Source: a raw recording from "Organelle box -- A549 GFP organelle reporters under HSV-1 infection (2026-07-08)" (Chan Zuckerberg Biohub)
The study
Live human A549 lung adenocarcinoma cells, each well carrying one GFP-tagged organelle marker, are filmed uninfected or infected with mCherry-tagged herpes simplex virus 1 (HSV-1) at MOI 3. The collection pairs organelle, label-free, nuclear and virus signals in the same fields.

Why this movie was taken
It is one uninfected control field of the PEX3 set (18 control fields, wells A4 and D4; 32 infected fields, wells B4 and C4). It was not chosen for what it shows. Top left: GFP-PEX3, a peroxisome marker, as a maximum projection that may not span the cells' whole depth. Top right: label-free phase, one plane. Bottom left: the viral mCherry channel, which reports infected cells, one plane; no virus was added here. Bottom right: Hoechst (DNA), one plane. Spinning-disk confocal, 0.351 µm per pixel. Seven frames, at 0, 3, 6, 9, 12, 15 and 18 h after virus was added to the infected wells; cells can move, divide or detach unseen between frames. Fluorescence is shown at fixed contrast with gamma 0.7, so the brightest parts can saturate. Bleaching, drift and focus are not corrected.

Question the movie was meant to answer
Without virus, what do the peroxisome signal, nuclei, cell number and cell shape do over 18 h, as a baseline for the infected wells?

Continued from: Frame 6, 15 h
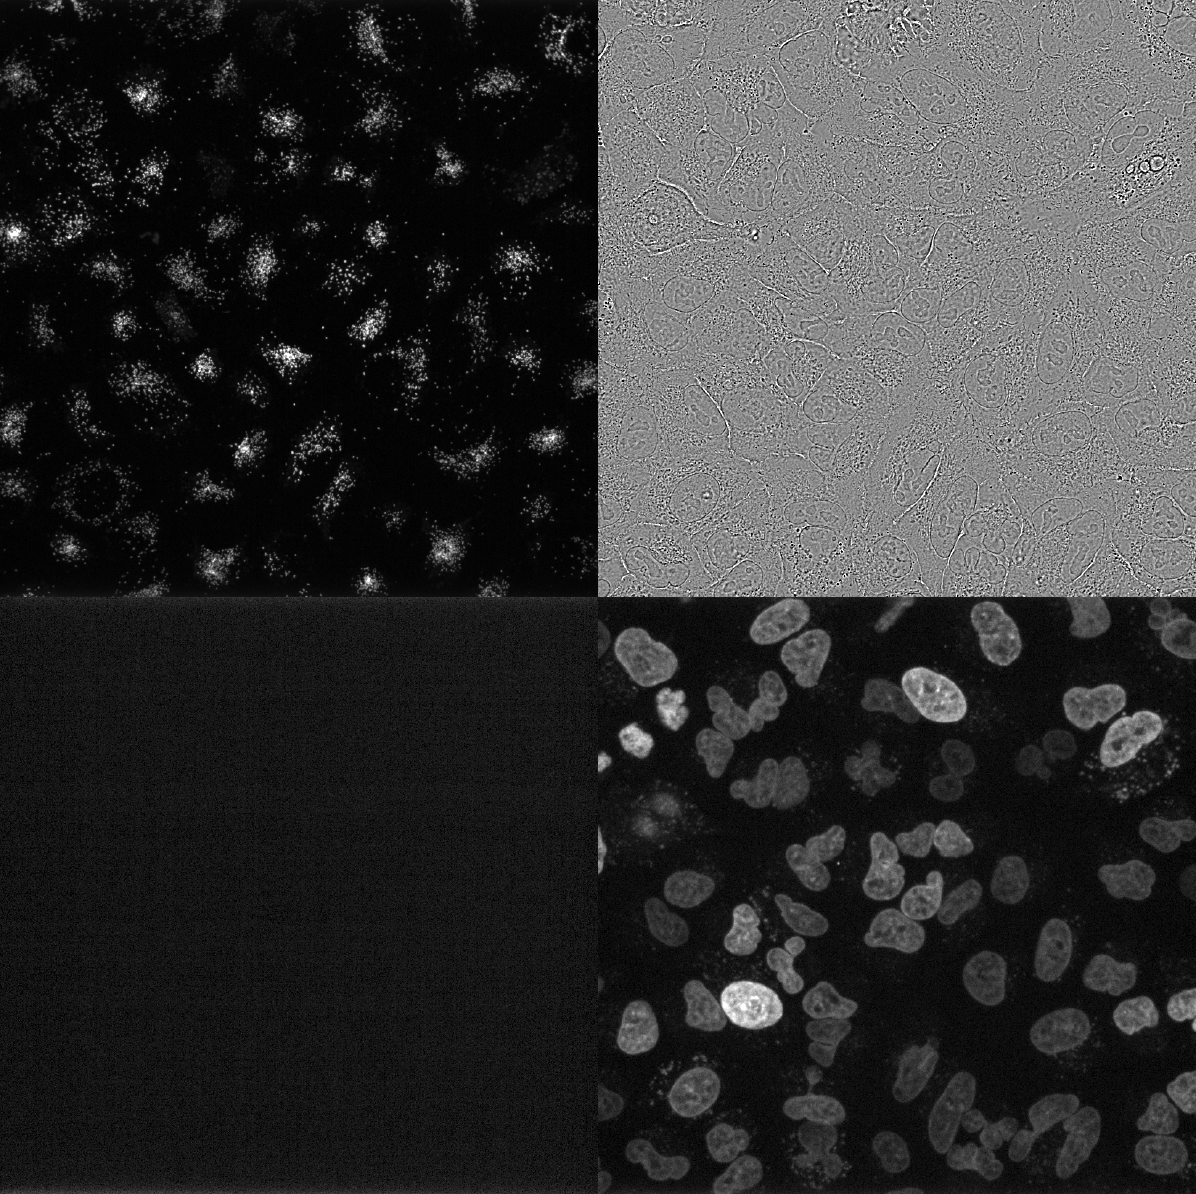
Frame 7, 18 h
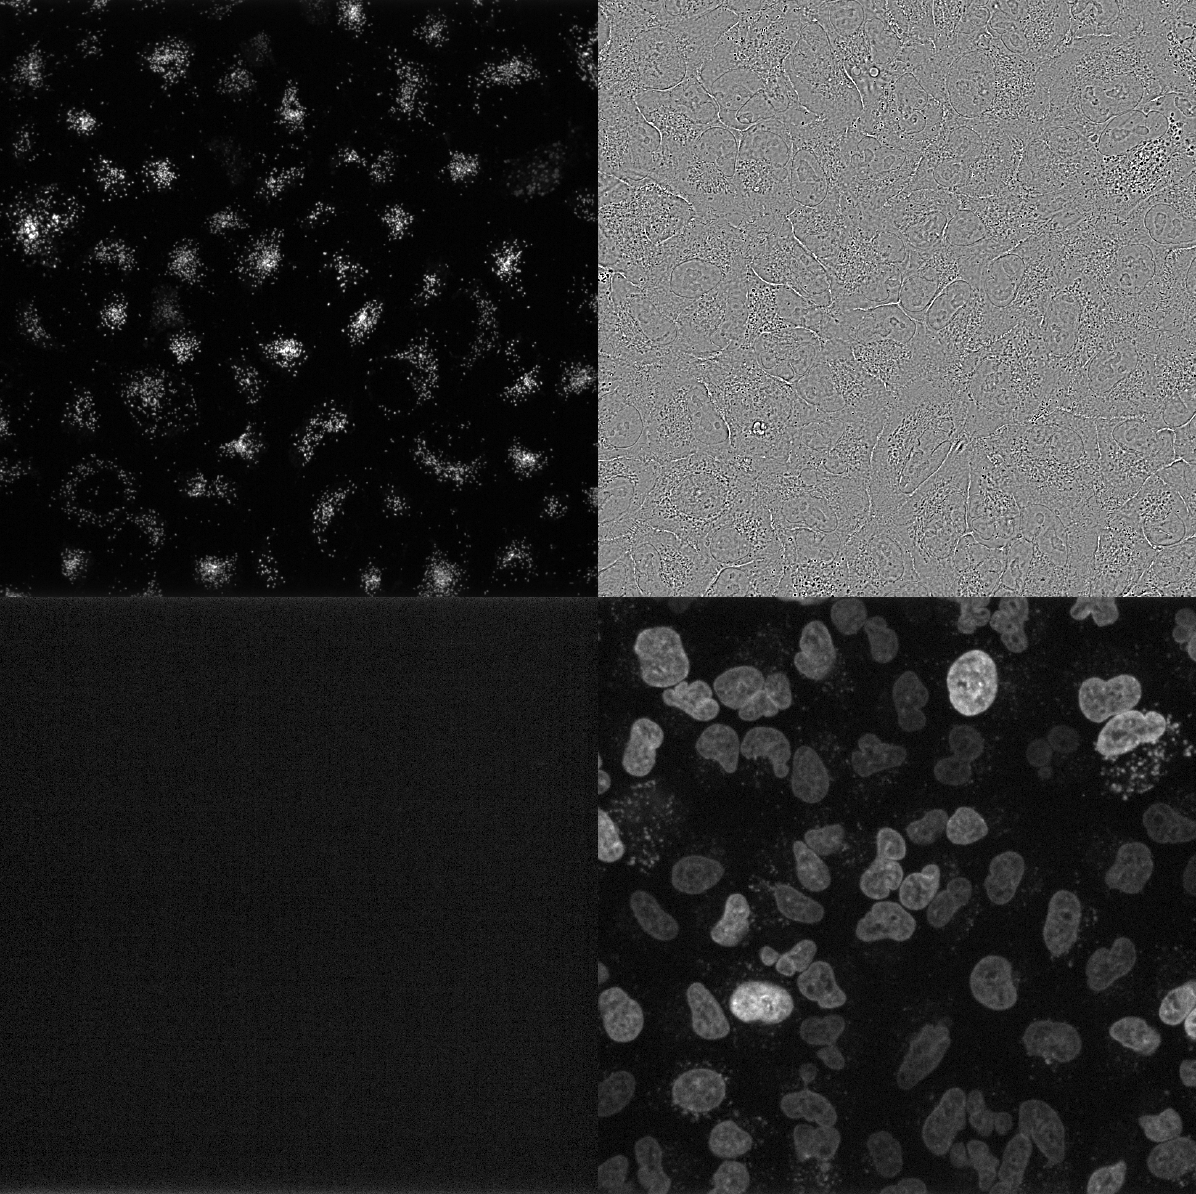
The uninfected sheet ends the movie mostly in interphase, with no clear mitotic figure visible. With so few mitoses per frame this could be chance, since other uninfected fields still show mitoses at 18 h. The two ragged, bright nuclei from 15 h have decondensed into dimmer, lobed ones, confirming recent mitotic exit, and a compact peroxisome cluster now lies beside one of them, consistent with regathering on interphase microtubules.

The knobbly cell with the rod-like nucleus is gone, but a patch of faint PEX3 haze like its own persists beside two dim, smooth nuclei. It therefore probably survived and spread again, perhaps after division, though detachment and inward migration are possible. Its nucleus was too dim for a metaphase plate in focus.

One multilobed nucleus has become smoother, suggesting that some post-mitotic lobing is remodelled; other two- and three-part nuclei persist. The stressed cell keeps its nucleus but has lost its large vacuoles from this plane, with more granules and Hoechst-positive specks. The binucleate cell is also full of specks, its nuclei now outside the plane, and fainter specks have increased across the sheet. Dye may be collecting in endolysosomes generally.

Peroxisomes remain discrete puncta, with no rise per cell, and the viral channel stays empty. The baseline is therefore crowding, division-linked peroxisome rearrangement and frequent nuclear lobing.

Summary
This uninfected A549 sheet stays attached and keeps dividing, sharing its peroxisomes among a growing number of cells. At 0 h most cells are spread, with PEX3-marked puncta clustered beside or curved around the nucleus, probably held there by microtubule transport. Paired nuclei suggest division by 3 h. A condensed cell at 6 h gives way to two nuclei at 9 h, when two metaphase plates, a probable prometaphase cell and a fourth rounded cell at the field edge appear. Those divisions are probably finished by 12 h, when others are under way. In dividing cells the peroxisomes spread out, then regather near each daughter, so both inherit some of the existing pool. By 15 h nuclei are crowded, and some re-form lobed. No mitotic figure is clear at 18 h, but mitosis takes about an hour, sampling is every 3 h and other control fields still show mitoses then, so a real slowdown is unproven. A vacuolated cell and a speckled, binucleate cell suggest that stress occurs without virus.

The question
The movie answers this largely. By eye, nuclei rise from the high forties at 0 h to the low or mid seventies at 18 h; lobing, focus and migration make this approximate. Cells become more closely packed, and many nuclei become smaller. Median nuclear Hoechst falls by about half, largely because daughters share the mother's dye: one probable mother's signal was split almost equally, while some undivided nuclei did not dim. Lobed nuclei are present from 0 h, and some arise after division (12 to 15 h). Cells round transiently in mitosis (9 and 12 h), then flatten. Total PEX3 signal stays within about 7% of its starting value, so PEX3 per nucleus falls by roughly a third as nuclei multiply. Detected puncta rise by about a third, no faster than nuclei, so there is no general rise per cell; crowding within clusters makes puncta counts approximate. The viral channel stays empty throughout. Three other control fields, two from the second well, also keep total PEX3 within about 15% from start to end, whereas it falls by about 60% in one infected field. Uncorrected bleaching or focus could still hide modest changes.

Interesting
1. Hoechst-positive specks increase several-fold across the sheet, and most densely in the vacuolated cell and the binucleate cell, whose specks are clear by 9 to 12 h. Dye may be leaving nuclei and collecting in acidic endolysosomes, so specks alone need not mean damage. A bright peroxisome cluster beside the binucleate cell at 18 h appears to belong to a neighbour entering the field, not to stress-induced growth. The increase is fairly certain, its cause is not; LysoTracker, and fields without repeated ultraviolet exposure, would test it.

2. A few cells keep a dim PEX3 haze, and the elongated cell has only weak puncta throughout; its signal dips at 6 to 9 h and recovers without net gain, though its spots look coarser by 15 to 18 h. They may express little GFP-PEX3, missort it to other membranes, or autofluoresce. The dim signal is clear, its cause is not. Catalase and PMP70 staining, with untagged controls, would separate these.

3. One large nucleus, the brightest at 0 h, remains single at 18 h while neighbours divide. It may be polyploid or arrested, but its Hoechst signal is at least four times that of typical neighbours for only a modestly larger area, and more than halves by 18 h, so excess dye that is later lost, or bleached, is likely to contribute. Its persistence is fairly certain. DNA content, EdU and p21 measurements would test this.

